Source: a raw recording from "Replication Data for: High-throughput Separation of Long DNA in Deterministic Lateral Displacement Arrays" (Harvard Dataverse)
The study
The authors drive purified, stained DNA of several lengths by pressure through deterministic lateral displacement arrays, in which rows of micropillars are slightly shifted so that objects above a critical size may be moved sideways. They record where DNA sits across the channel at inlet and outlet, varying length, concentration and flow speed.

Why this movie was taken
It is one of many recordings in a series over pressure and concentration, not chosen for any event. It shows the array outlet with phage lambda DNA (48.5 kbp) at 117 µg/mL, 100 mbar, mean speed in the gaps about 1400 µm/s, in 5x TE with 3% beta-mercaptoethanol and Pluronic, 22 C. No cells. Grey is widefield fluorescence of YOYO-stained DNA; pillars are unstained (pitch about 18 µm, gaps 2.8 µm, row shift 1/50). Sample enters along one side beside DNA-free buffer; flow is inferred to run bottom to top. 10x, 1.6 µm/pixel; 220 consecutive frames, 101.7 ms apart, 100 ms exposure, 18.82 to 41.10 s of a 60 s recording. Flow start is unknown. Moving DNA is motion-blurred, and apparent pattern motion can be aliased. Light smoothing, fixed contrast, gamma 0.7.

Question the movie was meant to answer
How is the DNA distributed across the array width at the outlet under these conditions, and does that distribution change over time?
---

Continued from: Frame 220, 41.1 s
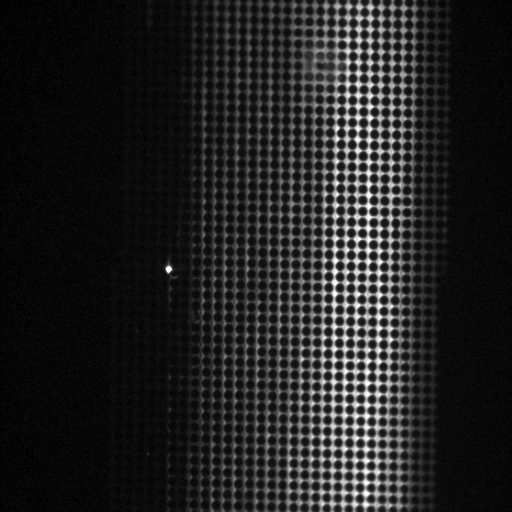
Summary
Pressure drives lambda DNA, at about its overlap concentration, through narrow gaps between pillars. From 18.8 to 41.1 s, DNA kept a broad off-centre band, with dimmer lanes by the near wall, a gradual decline across the array and nearly empty far lanes. Isolated DNA objects crossed the far lanes at about 0.4–0.6 mm/s, so molecules were renewed while the pattern persisted.

The pillars were displacing DNA sideways. The brighter isolated objects kept to their pillar columns over about 40 rows, whereas fluid following the stepped walls would have shifted by about 0.8 lane. Density streaks in the moderately filled lanes likewise stayed in their columns. Relative to the channel, this moves DNA away from the near wall.

Disturbances entered from upstream and travelled along the lanes, at about 0.4 mm/s in moderately filled lanes and 0.23–0.28 mm/s in the densest. In the dense band, a thinned flank entered from about 24.5 s, and crowded or broadened sections near 27.8, 29, 31.1, 33, 36 and 38.9 s. DNA filled the two outermost lanes from about 21 s at the inlet end and had left the outermost by about 32 s near the outlet. A probable DNA aggregate stayed lodged throughout.

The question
The movie answers this largely. DNA reaches most lanes, concentrates off-centre toward one wall, and is nearly absent by the other; frames at 18.8, 32.1 and 41.1 s share this profile. The bulk does not shift lastingly, but flanks change by a lane or two: the inlet-side flank is sharper at 28.4 s and more graded at 29.7 s, and that broadening reaches the outlet by 31.5 s. After about 31.5 s, the three outermost DNA-bearing lanes carry roughly 30–60% less than before 29 s, and the dense band's sparse-side flank about 15% more. Bumping is visible within the view for isolated objects and moderately filled lanes, but the densest lanes lose their pattern too quickly to tell. Without the inlet profile, total displacement is unknown. Brightness was not calibrated to concentration, and 22 s with unknown flow start cannot exclude slower drift.

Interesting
1. Bumping differs between conditions. In the companion recording at 6 µg/mL and 500 mbar, streaks pass to the next lane toward the near wall about once per 50 rows, following the flow, and DNA stays nearer that wall; at 117 µg/mL and 500 mbar most keep to their columns, as here. I am confident of the paths, but not that concentration alone causes the difference. Imaging one device at several concentrations and equal flow would test it.

2. Disturbances recur irregularly and travel within single lanes. Other work finds DNA waves in quadratic arrays at high concentration and flow speed (PMC10893274, PMC10603618), so elastic fluctuations are possible. However, lane-bound fluctuations also occur in the dilute recording, where coils should not overlap, so uneven supply could suffice. I am confident they recur, but unsure of cause. Simultaneous imaging of inlet and outlet would separate these.

3. Disturbances move nearly twice as slowly in the densest lanes as in moderately filled ones, probably because overlapping coils raise viscosity. I am confident of the gradient, less so of the cause: the thin outermost edge is also slow, and a disturbance need not move at the fluid's speed. Small tracer beads in a second channel would measure flow lane by lane.

4. The drop in DNA beside the near wall keeps a constant distance from the stepped wall, instead of following the pillar columns as the bumped DNA does. Altered wall flow, or DNA there following the fluid, could explain this. Confidence is moderate, because uneven illumination could contribute. An unshifted array would test it.

